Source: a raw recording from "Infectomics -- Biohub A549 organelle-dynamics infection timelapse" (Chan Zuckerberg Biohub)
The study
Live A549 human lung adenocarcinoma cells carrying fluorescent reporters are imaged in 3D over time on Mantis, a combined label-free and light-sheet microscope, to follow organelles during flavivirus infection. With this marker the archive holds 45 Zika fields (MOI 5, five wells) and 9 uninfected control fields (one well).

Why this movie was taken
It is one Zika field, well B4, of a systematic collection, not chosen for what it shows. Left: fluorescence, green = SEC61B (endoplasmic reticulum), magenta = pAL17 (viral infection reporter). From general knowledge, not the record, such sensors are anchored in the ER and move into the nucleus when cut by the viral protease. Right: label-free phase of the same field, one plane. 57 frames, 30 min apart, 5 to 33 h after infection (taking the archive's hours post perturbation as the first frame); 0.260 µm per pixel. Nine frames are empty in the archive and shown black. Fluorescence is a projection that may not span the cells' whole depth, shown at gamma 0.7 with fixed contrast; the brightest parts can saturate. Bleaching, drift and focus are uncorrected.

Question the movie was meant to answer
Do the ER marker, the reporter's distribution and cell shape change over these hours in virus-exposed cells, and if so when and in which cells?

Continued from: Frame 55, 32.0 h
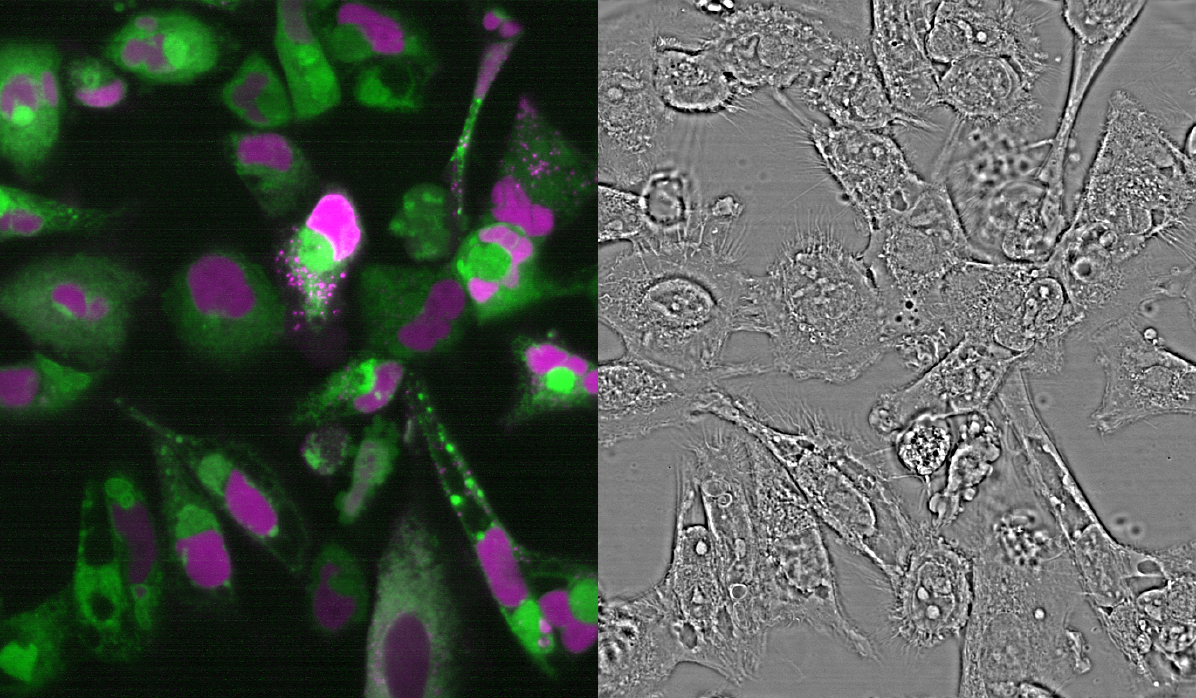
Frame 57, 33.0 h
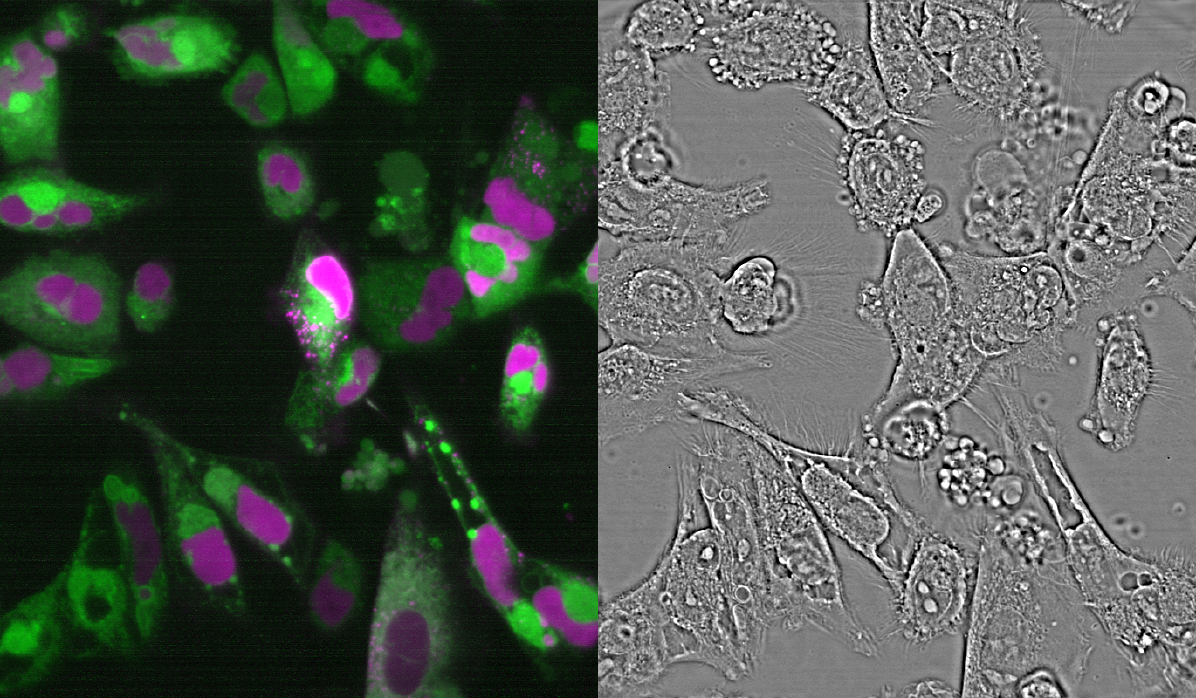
The virus-exposed population ends with more contraction and membrane blebbing, now including cells that shifted their pAL17 late. The broad cell left of the brightest pAL17 cell, whose nucleus overtook its cytoplasm near 24 h, stays flat through 32.5 h, but by 33.0 h it is a small phase-dense body with long retraction fibres trailing behind. Its shrunken nucleus keeps pAL17, so early apoptosis or abrupt detachment fits better than mitosis. The cell above the brightest one rounds and blebs with its nucleus intact, and the right-edge cell pulls into a compact spindle, keeping its pAL17-filled nuclear lobes around SEC61B. Either could still recover.

The oval corpse's SEC61B-containing bleb balloons further. The brightest pAL17 cell remains spread, its nucleus curving around gathered ER. The large spread cell at the bottom still holds more pAL17 outside its nucleus than in it.

Over 28 h, nuclear entry of pAL17 spreads from a few cells at 8 to 10 h to nearly all measurable survivors, with SEC61B clustering, vacuolation and then death. Uninfected fields show none of the nuclear shift and stay nearly confluent, so infection is the likeliest cause, although only viral-antigen staining would prove it in each cell.

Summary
These A549 cells carry SEC61B, an ER translocon subunit, and pAL17, a sensor expected to enter the nucleus when viral protease cuts it. Zika translates and replicates on ER membrane. At 5 h the ER was spread through most cytoplasms and nuclear pAL17 was about half the cytoplasmic level, as in uninfected cells. Nuclear pAL17 overtook the cytoplasm first in one left-hand cell near 7.5 h, in several by 9.5 to 10.5 h, in nearly half of measured nuclei by 13 h and in most by 14.5 h. A few diffuse-ER cells followed only at 20 to 27 h. SEC61B gathered into juxtanuclear masses over the same hours, often beside indented or lobed nuclei. At least eleven cells divided between 6.5 and 15.5 h, releasing and re-importing nuclear reporter. Large, partly reversible vacuoles appeared from 19 h. After one early death at 6 h, apoptosis-like deaths clustered from 23 h, leaving gaps.

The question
Yes for this field: all three features change, asynchronously. The shift is a rise within nuclei plus loss from cytoplasm, so bleaching does not explain it. Two uninfected fields from one well, which overlap, stayed at the 5 h ratio through 33 h, kept dividing and filled their gaps. Two other Zika fields from different wells shifted between about 9 and 14 h. Infection is therefore the likeliest cause. Tracked deaths follow the shift: the first cell to shift died about 15 h later, the blebbing SEC61B-bright cell about 14 h, and the oval one 7 to 8 h. This resembles other A549 work, where more than half of cells died within 16 h of nuclear entry (PMC5850402). Cells with almost no pAL17 cannot be classified. Nuclear curvature and lobes also occur in uninfected cells, so they are weak signs alone. Rounding is mostly mitosis early and increasingly death from 23 h. No antigen stain proves infection cell by cell.

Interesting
1. Infection seems to come in two waves. Sister cells born at 7 h kept cytoplasmic pAL17 and diffuse ER past 20 h, then shifted near 24 and 26.5 h; the large spread cell at the bottom edge still had not clearly done so at 33 h. They may have been infected by virus from neighbours, slow, or resistant. The timing is clear, its cause uncertain. Viral RNA or NS3 staining, and washing with neutralizing antibody after the inoculum, would separate these.

2. Nuclear reporter is repeatedly lost and regained, at 14 to 15 h through division and at 17.5 and 30.5 h in right-edge cells, where mitosis or envelope rupture is possible. Nuclei then refill as lobes around SEC61B masses. ER masses might obstruct envelope closure, but errors of this cancer line could do the same. Chromatin and lamin markers in 3D, in infected and control cells, would test this.

3. Divisions were frequent until 15.5 h, with only possible ones afterwards, whereas uninfected fields kept producing rounded and paired mitotic cells to 32 h. Infection may slow the cycle or remove cells before they divide. Confidence is moderate, with one control well. Lineage tracking with a cell-cycle reporter across all Zika and control fields would test it.

